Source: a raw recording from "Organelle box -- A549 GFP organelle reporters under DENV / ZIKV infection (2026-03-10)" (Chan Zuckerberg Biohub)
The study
Live A549 human lung adenocarcinoma cells, each well carrying one GFP-tagged organelle marker, were imaged in 3D every 6 h on a spinning-disk confocal, in two uninfected wells, a Dengue virus well and a Zika virus well.

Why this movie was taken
It is one field of uninfected control well A2, from a collection made to follow organelle markers with and without infection. The H2BC21 set has 31 uninfected fields (A2, B2), 16 Dengue (C2) and 16 Zika (D2). Fields of one well may overlap and are not independent replicates. The field was not chosen for what it shows and may be uneventful. Left: GFP-tagged H2BC21, a chromatin marker, as a maximum projection that may not span the cells' whole depth (gamma 0.7; the brightest parts can saturate). Right: label-free phase of the same field, one plane, reconstructed from brightfield. There are only 4 frames, at 0, 6, 12 and 18 h after the first; cells can move, divide or detach unseen between them. Scale 0.353 µm per pixel. Bleaching, drift and focus were not corrected. No virus was added to this well.

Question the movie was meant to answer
Without virus, what do the number, arrangement and shape of the cells, and the appearance of their chromatin, look like over 18 h, as a baseline for the infected wells?

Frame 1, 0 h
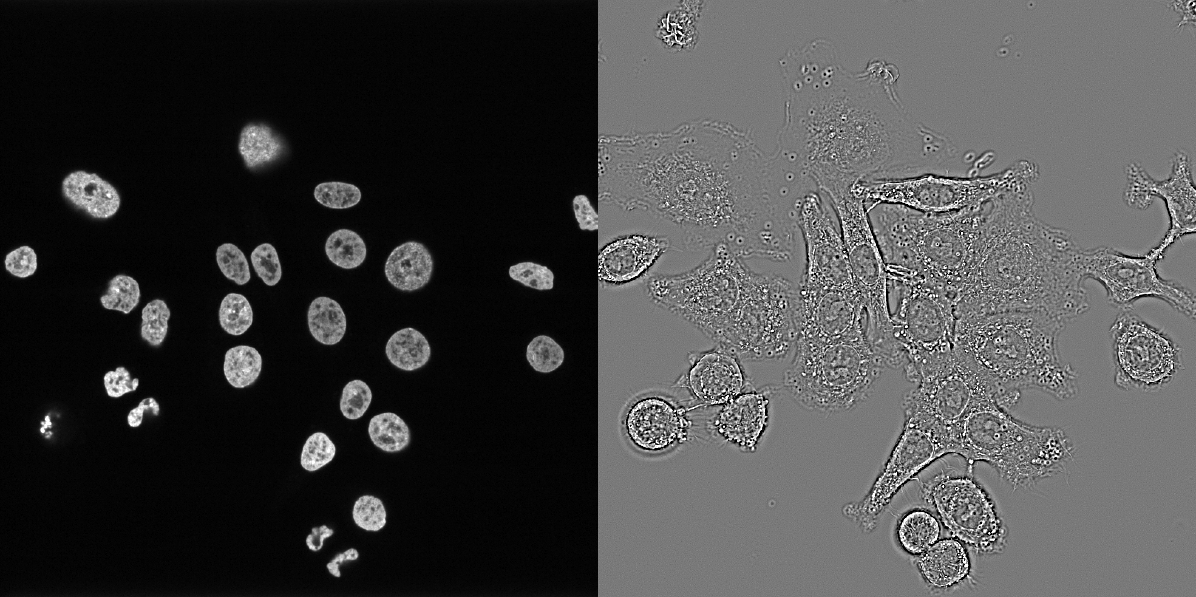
These uninfected A549 cells, an epithelial line from a lung adenocarcinoma, are growing as a loose, sub-confluent colony with open substrate around it. GFP-H2BC21, a core histone, is built into nucleosomes, so its signal reports DNA packing: interphase chromatin fills the nucleus but is excluded from nucleoli, and it condenses in mitosis or apoptosis. Dengue and Zika replicate in the cytoplasm, so the infected wells ask whether infection indirectly changes nuclei, division or survival; this well shows what happens without virus.

Most of the roughly 26 chromatin bodies are interphase nuclei, oval and finely textured with dark nucleolar gaps, in cells that are flat and spread, several extending lamellae or tapered processes into free space. Two very broad cells at the colony's upper edge carry large nuclei, possibly polyploid.

The population is probably proliferating: at the lower edge, two touching, rounded cells hold small, bright, bent nuclei, as expected of daughters just out of mitosis. Near the left edge, a rounded cell contains only bright chromatin clumps, either mitotic chromosomes partly missed by the projection or apoptotic fragments. Its two neighbours have compact, lobed nuclei, perhaps from a recent, imperfect division or from stress. Irregular nuclei therefore exist here at baseline, and later frames may separate recovery from death.

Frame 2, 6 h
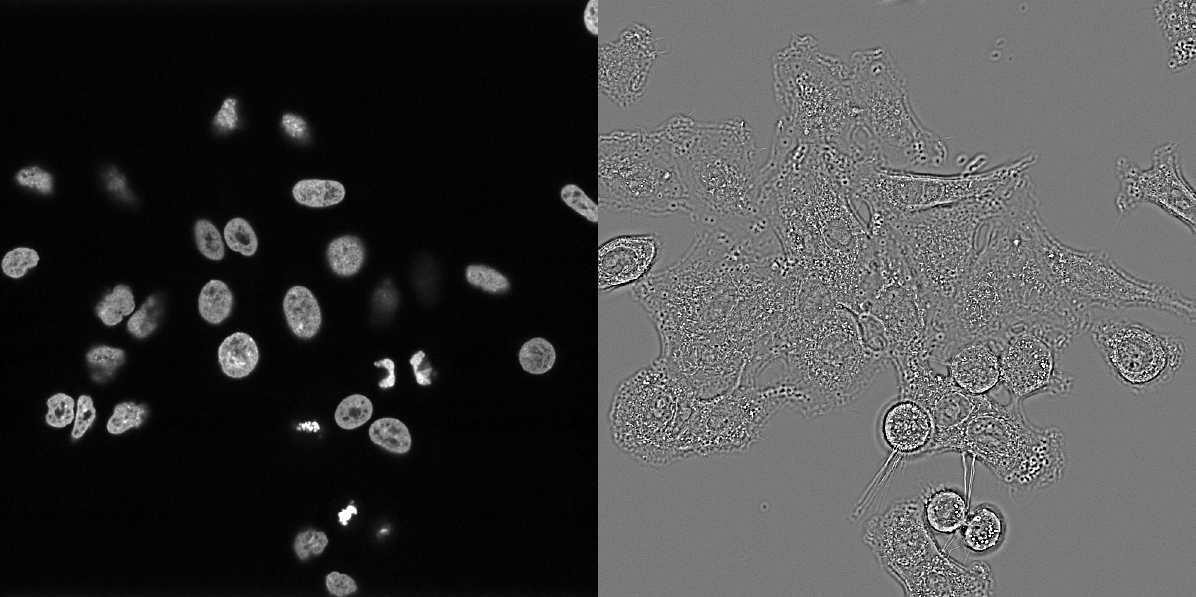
The colony is dividing: about 26 chromatin bodies have become about 33, with no clear death. Position suggests about six divisions, plus one nucleus newly visible at the upper-right corner. At the upper edge, each very broad cell has given way to two smaller, flat cells with smaller nuclei, so those large nuclei were more likely replicated, pre-mitotic ones than stably polyploid. A third large nucleus, right of the colony's centre, has probably divided too: two dim, smaller ones lie there, blurred more likely because they sit partly outside the projected depth than because they lost chromatin. The trio near the left edge has flattened, and a close pair of nuclei now lies where the rounded cell was; this favours mitosis over apoptosis, though binucleation is possible. The lower pair has also re-spread, its nuclei relaxing into ovals as expected of daughters entering G1.

New divisions are under way. A formerly elongated cell has rounded around a bar of condensed chromosomes, probably metaphase, leaving retraction fibres toward its old tip; in other cultured cells such fibres guide daughter re-spreading [PMC7614879]. Its lower neighbour is now a touching rounded pair, and compact, curved nuclei mark new daughters at the colony's right.

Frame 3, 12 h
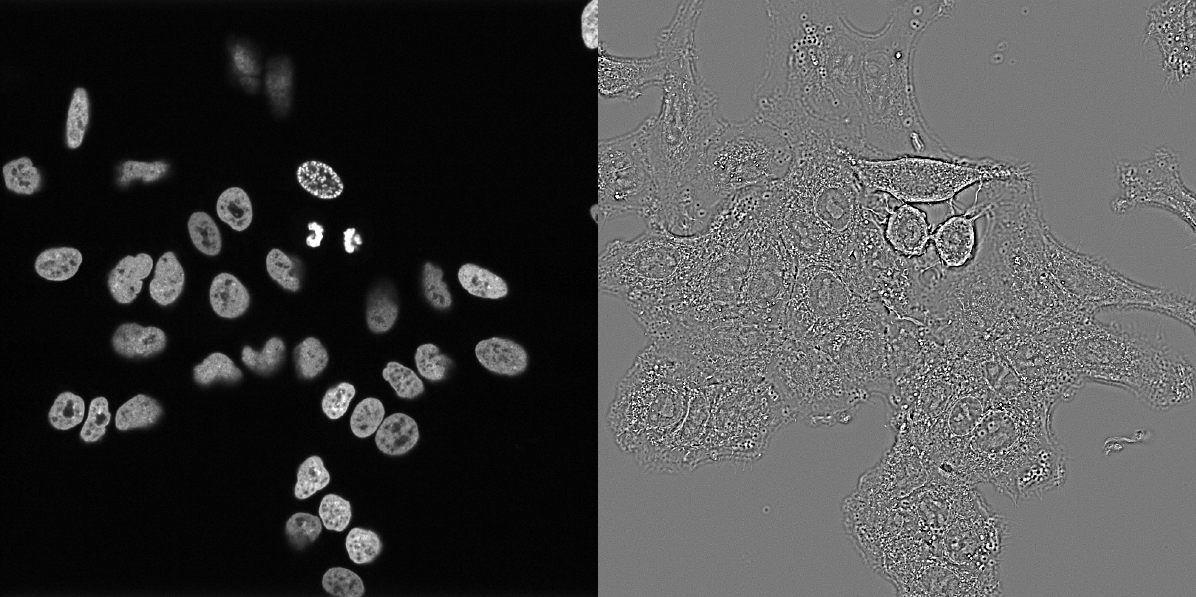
The colony keeps proliferating, reaching about 37 chromatin bodies without clear death. Last interval's divisions have resolved: the metaphase cell's rounded body is gone, its probable daughters lying about 30 µm apart on either side of its place, while the lower rounded pair and the right-hand daughters have flattened, their compact chromatin opening into nuclei with nucleolar gaps. Two more cells, in the colony's centre and left of it, probably divided unseen, since each large nucleus there has given way to two smaller ones, one pair notched.

Two new divisions catch successive steps. In the elongated cell, H2BC21 has gathered into bright granules, many along the rim of a still-oval nucleus. This is probably prophase, with chromosomes condensing inside an intact envelope and the cell thickened but not yet round. Just below, two rounded cells meeting at a narrow contact hold compact, curved chromatin, consistent with telophase and cytokinesis. These two mothers and the two unseen dividers carried the four highest total H2BC21 signals among fully visible 6 h nuclei, as expected of replicated G2 chromatin, though depth also affects that signal.

Two compact interphase cells, at the left edge and right of the colony, have spread and joined their neighbours. Some nuclei remain notched, so irregular shape alone would not indicate infection.

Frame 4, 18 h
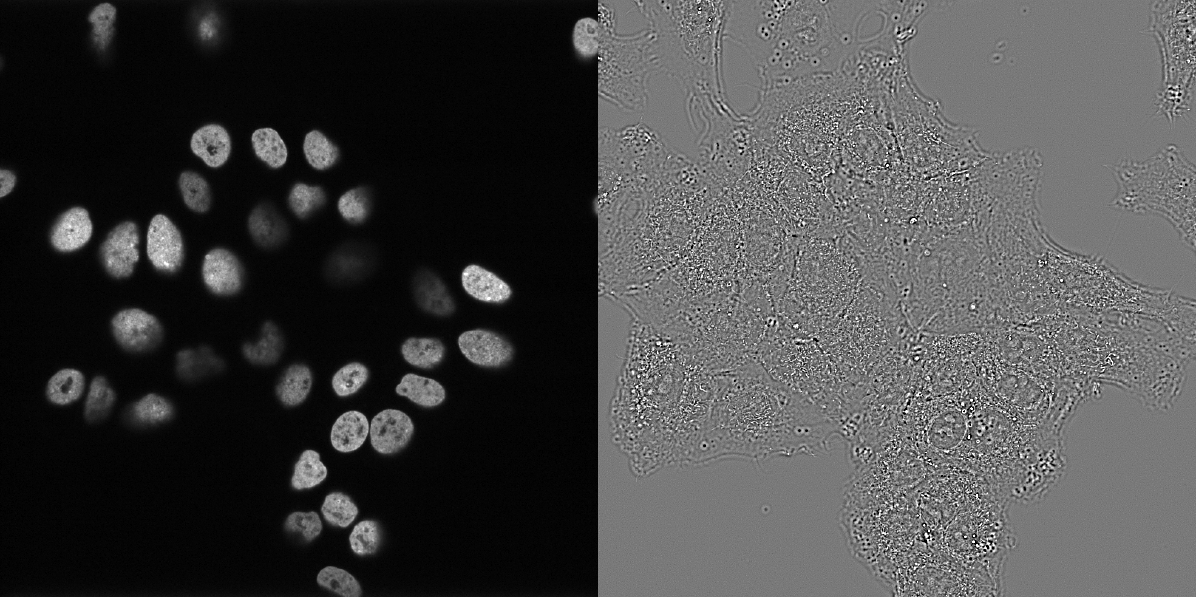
The colony's two 12 h divisions have apparently finished, and four interphase nuclei now lie where the prophase cell and telophase pair were. Their H2BC21 has decondensed into a fine texture, with clear nucleolar gaps in the upper two. The cells have re-spread into the sheet, as expected of daughters in G1. Parentage is inferred from position, but the granular nucleus was evidently entering mitosis, not dying.

The central upper cells moved together toward the open upper edge, several nuclei keeping their relative order. Post-mitotic spreading and lamellipodial crawling probably drive this advance. At least two upper cells have probably left the field, so the count of about 36 does not show that proliferation stopped. No mitotic or apoptotic chromatin is visible, but 6 h sampling easily misses roughly hour-long mitoses.

One notched nucleus has rounded, while another remains bent. The uninfected baseline is therefore proliferative, motile and variable in nuclear shape, without evident death. More blurred, dim nuclei probably reflect limited depth coverage, not chromatin loss.

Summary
These uninfected A549 cells cycle through growth, rounded mitosis and re-spreading, turning a loose colony into a more closed sheet. H2BC21, built into nucleosomes, tracks DNA packing: finely textured with nucleolar gaps in interphase, compact in mitosis. At 0 h, about 26 chromatin bodies included a probable daughter pair; a rounded cell with clumped chromatin could have been mitotic or dying. By 6 h there were about 33: smaller cells had replaced the two very broad ones, a third large nucleus had given way to two, and the ambiguous cell's place held two closely spaced nuclei, favouring mitosis. A probable metaphase cell and newly separated daughters showed division continuing. At 12 h, with about 37 bodies, those cells had flattened and decondensed their chromatin, two more large nuclei had each been replaced by a pair, and a probable prophase cell lay beside a telophase pair. By 18 h, four interphase nuclei occupied that region, and cells had advanced 9–24 µm toward the upper free edge, some probably leaving the field. The count of about 36 therefore does not show arrest.

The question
Partly answered. Without virus, chromatin bodies rose from about 26 to 37 by 12 h, then stayed near 36 as cells moved across the field boundary. Position matching suggests about eleven divisions in 18 h, most of them inferred from large nuclei or rounded cells being replaced by pairs. Separate cells spread and joined into a flatter, more continuous sheet: cells covered about 53, 58, 65 and 70% of the field at 0, 6, 12 and 18 h, so free substrate remained. Interphase chromatin stayed finely textured with nucleolar gaps, while compact mitotic or post-mitotic forms appeared at 0, 6 and 12 h. Nuclei were mostly oval, but some were notched or bent throughout. No clear death was seen. Six-hour gaps, limited depth and one field prevent reliable rates of division, death or chromatin intensity; nuclei also grew blurrier with time. Other control fields are needed, and no infection effect can be judged here.

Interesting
1. Visible mitoses lay close together: three neighbouring groups at lower right at 6 h, then two adjacent upper cells at 12 h. Related cells may keep similar cycle timing, or local crowding may influence entry. Confidence is low: the 6 h grouping is only marginally tighter than random choices of cells, and when the divisions inferred between 0 and 6 h are included, they are spread across the colony. Lineage tracking at 5–10 min intervals with a FUCCI reporter, compared with randomised positions, would test this.

2. Bent or lobed nuclei occurred both in fresh daughters and in flattened cells at 12–18 h; one bent nucleus at 12 h belonged to a pair that had probably divided since 6 h. They could reflect incomplete reshaping after mitosis, segregation errors or squeezing by neighbours. The shapes are clear, the cause uncertain. Lamin and centromere labelling with continuous 3D imaging could separate these.

3. The rounded metaphase cell at 6 h kept fibres reaching toward its former tip, and flattened cells occupied that area by 12 h. Retained adhesions may store positional memory for daughters, as known in other cultured cells [PMC7614879]. The fibres are clear; guidance is a guess. Laser-cutting them while imaging integrin and actin would test it.

